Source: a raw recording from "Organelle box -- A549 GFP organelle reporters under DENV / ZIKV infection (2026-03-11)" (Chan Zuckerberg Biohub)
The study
Live A549 human lung adenocarcinoma cells, each well carrying one GFP-tagged organelle marker, were filmed in 3D on a spinning-disk confocal in two uninfected replicate wells and in wells given Dengue or Zika virus. The collection allows organelle reporters to be compared across these conditions over time.

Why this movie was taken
It is one of nine Zika fields with this marker (well D3); Dengue (well C3) and uninfected (wells A3, B3) fields are the comparisons. Nobody chose it for what it shows. Left panel: GFP-tagged PNPLA2, a marker for lipid droplets, as the archive's maximum projection, which may not span the whole cell depth. Right panel: label-free phase of the same field, one plane, reconstructed from brightfield. Four frames, at 0, 6, 12 and 18 h after the first; filming began a few hours after virus was added, exact delay and dose not given. Scale 0.353 µm per pixel. No channel reports which cells are infected. Cells can move, divide or detach unseen between frames. Fluorescence is shown with gamma 0.7 and fixed contrast, so the brightest parts can saturate; bleaching, drift and focus are uncorrected. Fields of one well may overlap.

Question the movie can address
Do the distribution and brightness of the PNPLA2 signal, or the shape and number of cells, change over 18 h in a Zika-exposed well, and if so how?

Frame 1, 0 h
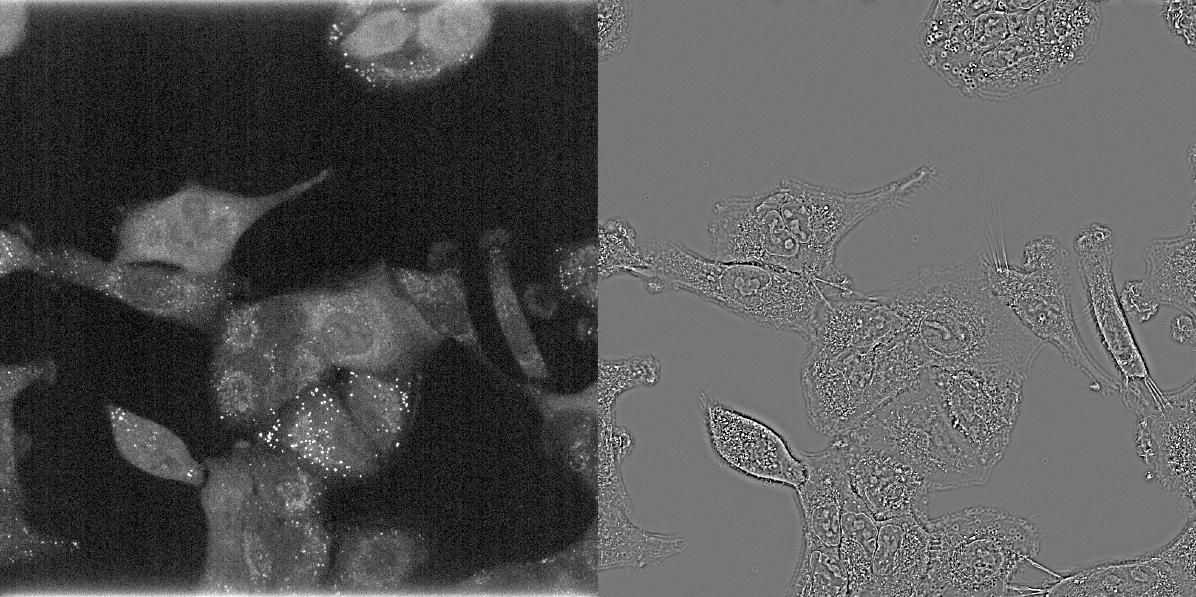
These A549 cells carry GFP on PNPLA2 (ATGL), the lipase that makes the first cut in stored triglyceride. Lipid droplets bud from the ER as neutral-fat cores under a phospholipid monolayer. PNPLA2 reaches their surface from the ER and cytosol, and there its activity depends on partners such as the co-activator ABHD5, so puncta report where the enzyme sits, not how fast it works. In other work, flaviviruses such as Zika replicate on remodelled ER, their capsid protein binds droplets, and infection can consume or enlarge droplet stores depending on the cell. The film asks whether enzyme distribution or cell survival shifts over 18 h.

At this first time point the population is already mixed. Two adjoining cells in the central island hold dozens of discrete bright puncta each, and the upper island and the isolated spindle cell hold fewer. In the upper island the puncta line the cell margin and sit on small round bodies that stand out in phase, direct support for enzyme-coated droplets; in the central cells the match is weaker, so those puncta are probably smaller droplets. Neighbours show mostly diffuse signal or fine grains gathered beside the nucleus, suggesting fewer or smaller droplets, or less enzyme recruited to them. Such variation is common in cultured cells and cannot be assigned to infection. Most cells are spread and in contact, with intact nuclei; the spindle cell and a thin, rod-like one are less spread, but widespread rounding or lysis is absent. As virus was added hours earlier, this is not an uninfected baseline.

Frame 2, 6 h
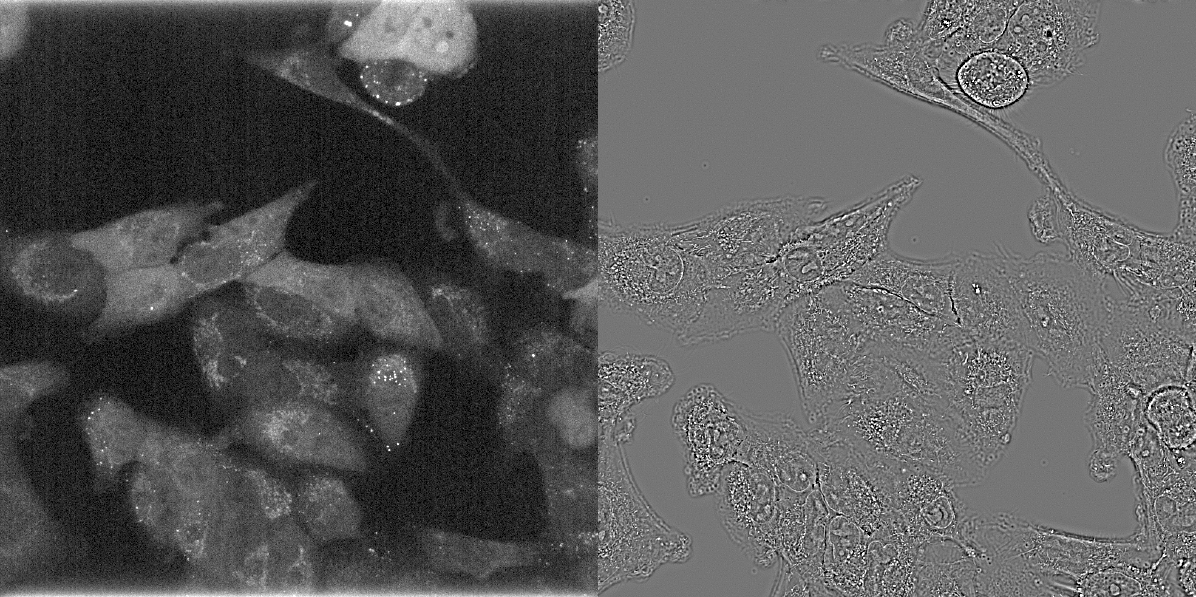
The enzyme has largely left bright puncta in the central island: of the two droplet-rich cells, probably only one still stands out, with a small cluster, though movement over six hours makes identities uncertain. Several cells now carry PNPLA2 signal in grainy, thread-like patches beside the nucleus, a pattern faintly present earlier. This could be enzyme on ER or on many tiny droplets, with some autofluorescence possible in such dim cells. Droplets may have been consumed by lipolysis or lipophagy, or the enzyme may have come off them; droplets outside the projected depth would also look lost. Zika could drive such consumption, but so could ordinary fasting or growth.

The cells remain motile and mostly attached. The isolated spindle cell is no longer recognisable and may have spread into the lower group, while a long, stretched cell now crosses the upper gap. Two cells are round and sharply bounded, one with puncta near its rim; either mitosis or early detachment fits. Widespread death is still absent.

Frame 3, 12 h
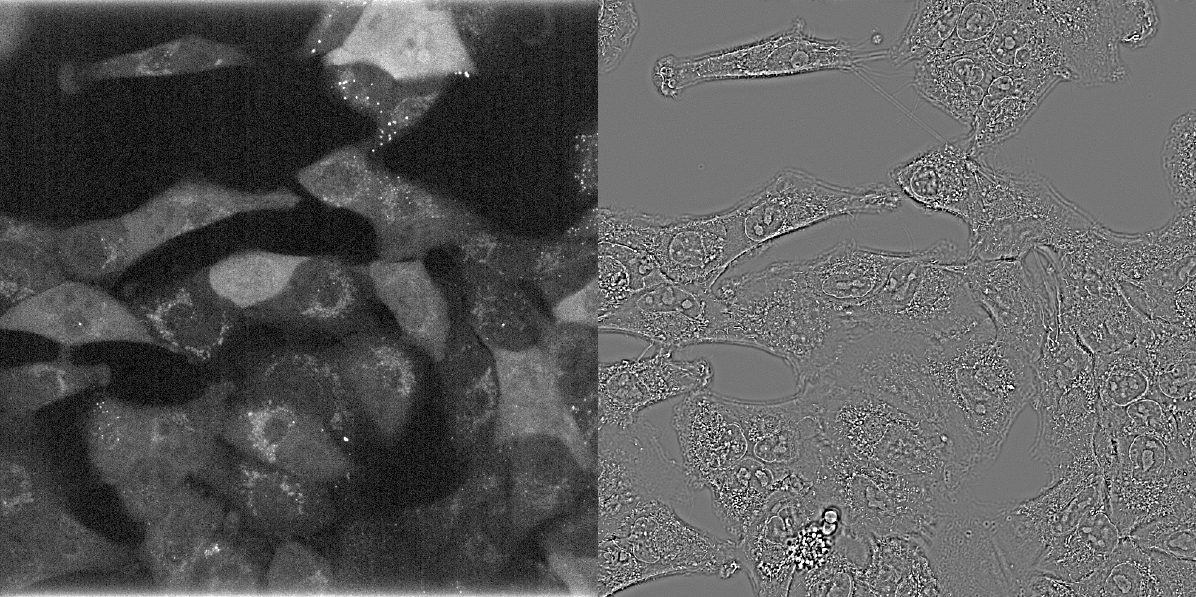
The grainy PNPLA2 strands now curve around a rounded zone about 10 µm across that, in several dim cells, is not the nucleus but lies against it. In phase this zone is granular and lacks nucleoli, while the nucleus sits to one side and in one cell looks flattened against it. The centrosome and Golgi normally occupy such a place, and a large one could do this. In Zika-infected glioblastoma cells, however, ER markers form a dense crescent around a dimmer perinuclear region of viral double-stranded RNA [PMC7708840], and in infected Vero cells mitochondria crowd beside perinuclear replication factories [PMC5915449]. Enzyme on ER or tiny droplets, or mitochondrial autofluorescence, pushed aside by such a factory would look like this. That makes infection plausible in these cells, but no marker here shows viral RNA.

In the central island, the cell that still held a punctate cluster now carries only grains of this kind; the brightest puncta across the island drop from about 20 to about 6.

The round cell with rim puncta has probably divided. In its place lie two flattened cells, each with its own nucleus and bright PNPLA2 puncta, as if droplets were shared between daughters. The other round cell is also gone, with only spread cells nearby, so mitosis now seems likelier than early detachment for both. Cells have also spread into the gaps, raising their cover from roughly 70% to 84% of the field. The stretched cell has probably pulled away, leaving a spindle cell trailing thin retraction fibres. In the lower group, a cluster of refractile, bleb-like bodies suggests one dying cell or its debris, while neighbours remain spread.

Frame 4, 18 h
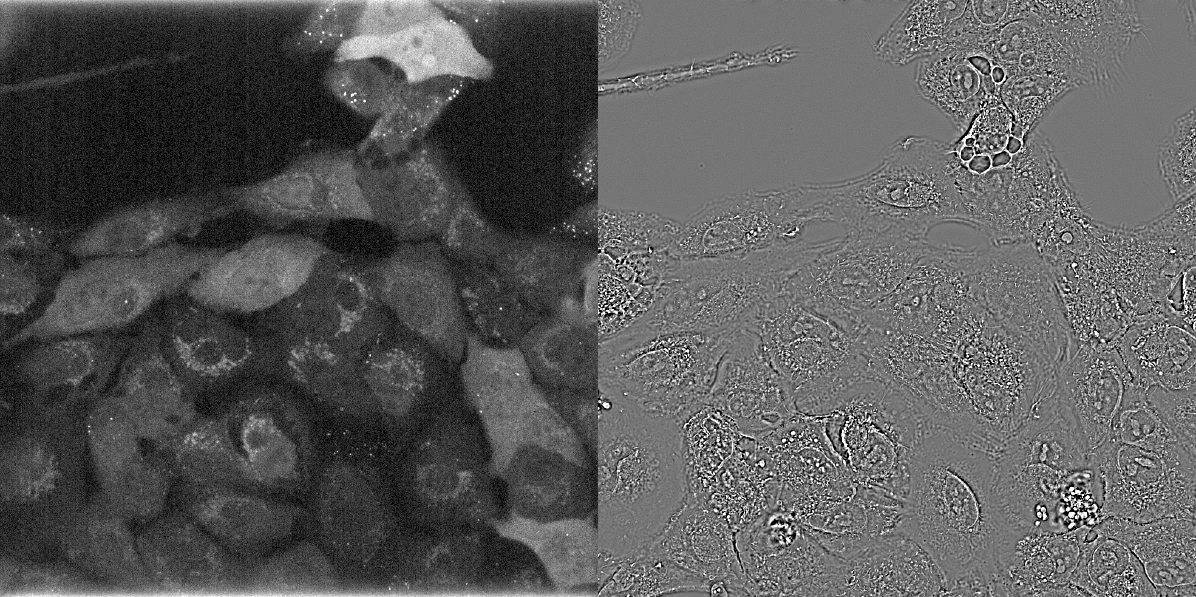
Several clear, vacuole-like compartments have appeared, the sharpest new change in cell structure. Where the upper and central islands meet, a ring of them, each about 4–8 µm wide, encloses a compact granular body, either the centre of one vacuolated cell or a separate small cell pressed between its neighbours. Two more lie along the border between a punctate cell and its bright neighbour. In all of these the PNPLA2 signal falls well below the surrounding cytoplasm, though not quite to the level of bare substrate, so they lack the enzyme coat expected of enlarged droplets. In other work, Zika drives paraptosis-like vacuolation from ER [PMC9555206], so infection is a plausible cause. Swollen endosomes or general stress could also fit, and the position at cell borders allows fluid-filled spaces between cells. The dark-bounded spaces at the side edges and in the lower group are less certain; one is angular, like a gap between cells.

One lower cell has a signal-free crescent along its side. It was already the cell with the brightest strands, and it contains both a nucleus and a rounded granular zone, so it is a whole cell lying within, over or beside another, or one flanked by a vacuole.

Strands still curve around such juxtanuclear zones, about 10 µm wide, in several dim cells without generally brightening, and bright puncta remain mainly in the upper island. Neighbours have closed much of the remaining gap in the lower group. The spindle cell has probably narrowed or moved mostly out of view, leaving a thin process. Two bleb-like clusters suggest limited death. No channel marks infected cells, so none of this can be assigned to Zika from this field.

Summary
A549 cells store triglyceride in ER-derived droplets, and PNPLA2 sits on them to begin lipolysis, so its puncta show enzyme location rather than activity. At 0 h two central cells, the upper island and a spindle cell carried bright puncta, while other cells had mostly diffuse or finely grained signal. The brightest puncta in the central island fell from about 100 to 20 by 6 h and to fewer than 10 by 12 h. Grainy strands, faint beside the nucleus at first, became clearer in several dim cells and by 12 h curved around a rounded, granular zone about 10 µm across, lying against the nucleus rather than being it. Puncta persisted in the upper island through 18 h, so within this field the loss was local. The cells kept moving and spreading, and cover rose from just over half the field to about 84% by 12 h. Two cells rounded at 6 h were gone by 12 h; one was probably replaced by two punctate daughters. Bleb-like clusters suggested limited death at 12 and 18 h, and clear vacuole-like compartments appeared at 18 h. No channel shows which cells were infected, so Zika's part in this is unproven.

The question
Partly answered. PNPLA2 distribution changed: counted at one fixed threshold, the brightest puncta across the field fell from 155 at 0 h to 56 at 6 h and 51 at 18 h. Two other fields of the Zika well also lost more than half by 6 h (254 to 91, 147 to 43), whereas three uninfected fields fell by less than a third or stayed level and ended above their start. Typical cell brightness did not change, although the brightest upper-island cell rose by roughly half. Cell cover increased in uninfected fields too, so spreading and growth need no viral explanation. Rings of clear compartments were seen at 18 h here and in one other Zika field, but in none of the three uninfected fields. These contrasts are consistent with a Zika effect, but the Zika fields come from one well, few cells are involved, and focus and bleaching are uncorrected.

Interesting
First, the strands ring a juxtanuclear zone, not the nucleus. Of the uninfected cells examined, those with a clear ring had it around a nucleus with nucleoli. In infected glioblastoma cells, ER forms a crescent around a viral RNA-rich perinuclear region [PMC7708840], so this may be a replication compartment. I am confident of the position in several cells, unsure of the cause; a large Golgi–centrosome area could also fit. Double-stranded RNA, Golgi and mitochondrial labels would test it.

Second, the 18 h compartments are depleted of PNPLA2 through the imaged depth, which fits dilated ER, endosomes or fluid trapped between cells better than coated droplets. I am fairly sure the spaces are real, unsure whether they are inside a cell. Membrane, ER and endosome markers with viral envelope staining would tell.

Third, some cells, notably one in the upper island from 6 h, have strong diffuse signal that includes the nucleus. This could mean high expression, free GFP released by cleavage, or cytoplasm above and below the nucleus. I am confident of the pattern, not the cause; optical sections and a GFP immunoblot would help.

Fourth, a lower cell at 18 h, complete with nucleus, has a signal-free crescent beside it, possibly entosis, in which one living cell enters another. Confidence is low; overlap or a vacuole fits too. Membrane and LAMP1 labelling with minute-scale 3D imaging would distinguish them.

